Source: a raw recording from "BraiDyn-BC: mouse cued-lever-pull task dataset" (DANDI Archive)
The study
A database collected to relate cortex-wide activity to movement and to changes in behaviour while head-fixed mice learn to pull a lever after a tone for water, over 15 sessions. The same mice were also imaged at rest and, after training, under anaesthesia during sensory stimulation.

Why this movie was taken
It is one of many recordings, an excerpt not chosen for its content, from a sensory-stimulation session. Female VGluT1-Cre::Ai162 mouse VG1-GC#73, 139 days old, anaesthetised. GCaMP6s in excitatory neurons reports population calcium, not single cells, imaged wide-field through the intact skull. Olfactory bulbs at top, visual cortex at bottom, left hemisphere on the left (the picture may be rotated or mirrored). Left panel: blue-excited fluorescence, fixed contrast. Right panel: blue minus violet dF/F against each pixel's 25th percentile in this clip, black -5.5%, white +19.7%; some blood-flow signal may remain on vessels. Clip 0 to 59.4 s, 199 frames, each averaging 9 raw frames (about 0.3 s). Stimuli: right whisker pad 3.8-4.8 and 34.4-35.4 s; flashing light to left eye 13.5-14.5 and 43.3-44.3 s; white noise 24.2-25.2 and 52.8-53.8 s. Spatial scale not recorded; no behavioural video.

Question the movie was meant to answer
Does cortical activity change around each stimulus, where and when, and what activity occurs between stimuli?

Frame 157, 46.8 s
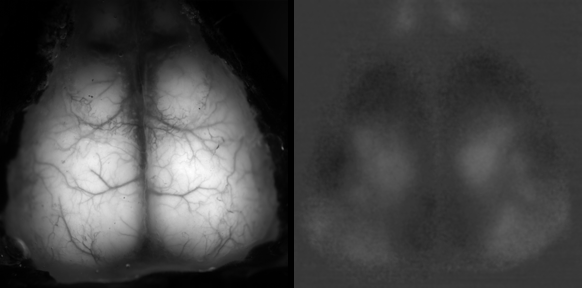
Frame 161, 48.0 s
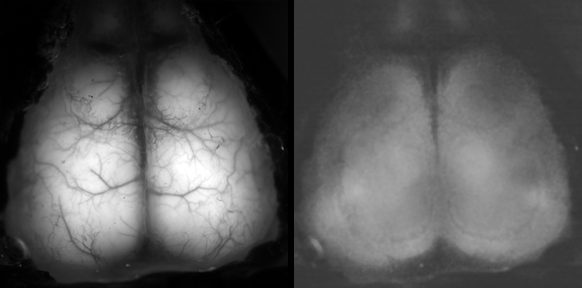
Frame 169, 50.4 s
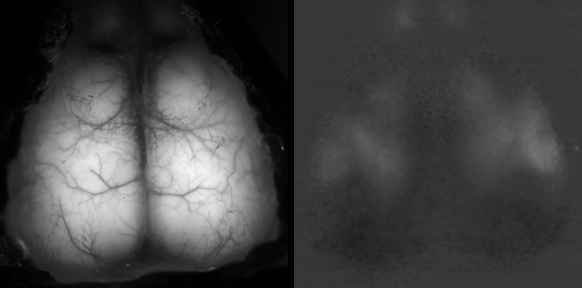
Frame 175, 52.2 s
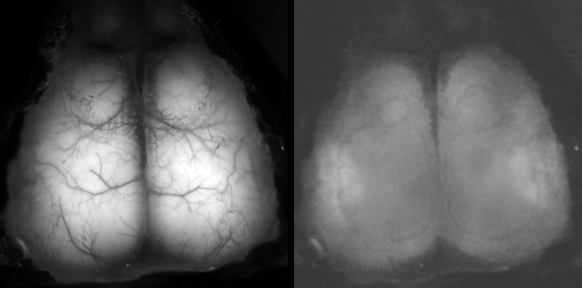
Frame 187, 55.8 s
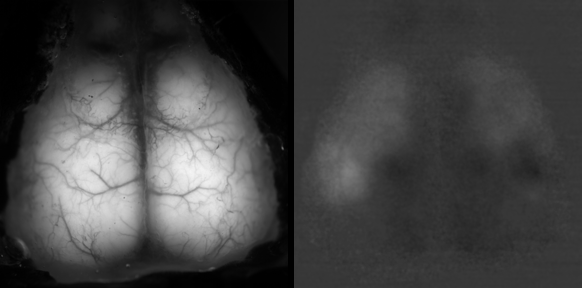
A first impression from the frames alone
The patch that fired most strongly in one wave becomes a round local gap inside the next. Seen: the right medial patch is among the brightest cortex at 49.2 s. At 52.2 and 52.5 s a small, round, dimmer area sits at about the same place while the surrounding cortex is active. The notes record that this patch rose early at 51.3 s, so it probably switched off before its neighbours rather than failing to join. They also report it rising first again at 53.1 s. Inference: this circuit may run ahead of its neighbours in both switching on and switching off, or carry local adaptation or inhibition from the 48-49 s surge. Most accounts of anaesthetised waves treat the active state as continuous, so a focal gap at a suspected starting site deserves a trace.

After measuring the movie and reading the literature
A small cortical disc goes quiet early
In one brain-activity wave of an anaesthetised mouse, a small round spot that lit up before the rest of the cortex also went dark first; the spot dims in several other waves too, and whether strong firing in the wave before causes the dimming remains unsettled.

Needed first and not possible here: raw-rate traces, the separate violet channel, and long recordings to test whether one wave shapes the next. The claim is therefore about one event and one place, not a mechanism.

Under anaesthesia this cortex cycles through large calcium waves every two to three seconds. The reader noticed that a right medial patch, very bright at 49 s, became a round dim spot in the next wave. The spot is there: about 20 pixels wide, three frames long (52.2-52.8 s), 0.9-1.1 percentage points below its surround on all sides. It appears in blue fluorescence alone, does not follow a vessel, and survives five baseline choices, so the dF/F display did not create it. Averaging nine raw frames cannot create a disc but does blur its timing, and a one-minute excerpt limits the counts.

The guess about timing is right for this wave. The territory reached half height 150 ms before the cortical median and fell 107 ms before it, ahead of essentially all other cortex, and it rose early again at 53 s. These leads are interpolated. It also peaked slightly lower than its edge, so earlier ending and weaker firing are not separated.

As a rule, running ahead fails: the territory was among the earliest tenth for both rise and fall in 1 of 17 waves, and in 0 of 19 in the same mouse two days earlier. Carry-over from a surge is undecided. Rank correlations are weak and not significant in both sessions. Yet the three largest preceding peaks here were all followed by a gap, against 2 of 14 others (p 0.015); the earlier session gave 1 of 3 against 0 of 16. This split was chosen after looking, and the mirror left site gave 0 of 3 here.

What the finding missed is that the spot is a fixed place. Of 987 positions it has the most closed-gap frames, 17 in eight episodes against a 95th percentile of three; its mirror position is another hotspot, and both sites show gaps again in the 137-day session. But most of these gaps come late in the fall or in troughs. Only the reported one of 18 waves had a gap at this site while the surround was still above half its peak. The simplest reading is a small territory, perhaps a limb or trunk field (inferred), with its own amplitude and timing.

The source paper's captions describe only averaged sensory maps. Focal starts and local asynchrony under anaesthesia are published; the nearest paper opened is PMC7835516. I found no report of this fixed disc, but it is a new case of a known kind, in one animal.

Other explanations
1. Adaptation or inhibition carried over from the 48-49 s surge, about 22%. For: at the right site the three largest preceding core peaks (16.7, 16.7, 15.1%) were all followed by a gap, against 2 of 14 other waves (Fisher p 0.015); at the registered site two days earlier, 1 of 3 against 0 of 16 (p 0.16). Against: this split was chosen after seeing the data; one of the five gaps is weak (0.33, near the trough), two followed modest peaks (10.0, 8.8%); rank correlations are not significant (rho 0.35, p 0.17 and 0.18, p 0.45; 0.38, p 0.13 and 0.21, p 0.39 with clipped frames removed); the mirror left site gives 0 of 3 against 2 of 14, and 2 of 3 against 7 of 16; the nearby right hotspot of the other session gives 0 of 3 against 3 of 16. Neither shown nor excluded.
2. Static difference in expression, baseline or gain, about 8%. For: core-surround difference correlates +0.47 with level, so gaps in troughs may partly be this. Against, for the reported event: the surround was at 8.5%, residuals are the clip's extremes, and the baseline choice does not matter.
3. Blood flow or vessel, about 3%. Violet was only inferred. Against: in blue alone, implied violet flat, round, gone one frame later.
4. Chance or selection, about 2%. Three consecutive frames at the clip's main gap hotspot.
5. White noise: starts at 52.8 s, after the gap appears.

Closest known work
Nearest opened: PMC7835516 (by passages), wide-field calcium imaging in isoflurane-anaesthetised rats. Same: focal onset, persistent local asynchrony, recurrent local waves, mirrored hemispheres. Differs: burst suppression; onset sites shift; no fixed disc switching off early in the passages read. What is left as new is only the fixed place of a recurrent round gap, in one mouse.
PMC10015011 (by passages): mouse voltage waves with local sources, sinks and saddles; no fixed recurring gap in the passages read.
PMC7189682 (by passages): wide-field GCaMP6f slow waves under ketamine, origin points and excitability maps, based on onsets.
PMC3704866 (opened): Up-state onsets and offsets across layers in rat visual cortex; no horizontal map.
PMC5401891 (by passages): mouse slow-wave motifs; some pixels end while others are being recruited.
PMC8790481 (abstract only): whole-brain model where local adaptation induces slow oscillations.
Kuroki et al. 2018, reference 32 of the source paper, on slow-wave hubs in association cortex (title; search in a check's batch did not find it, not opened), may be nearer.

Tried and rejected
Carry-over from the previous wave: rank correlations not significant, a post hoc top-three split favourable at the right site only; left undecided. 'First on, first off' as a rule for this patch: 1 of 17 and 0 of 19 waves. Cortex-wide onset and offset orders tend to agree (median rho 0.28, 0.30, 0.60, 0.55; positive in 12/17, 15/19, 22/27, 19/20 waves), but map smoothness inflates this and it says only that both fronts often travel the same way. The first 8-direction gap detector gave hits everywhere and was replaced by a comparison over all positions. A check returned nothing. Needed but impossible here: traces at raw frame rate, the separate violet channel, long recordings with enough waves, local electrophysiology.
Corrected since the first version: I had understated that gaps followed the largest surges.

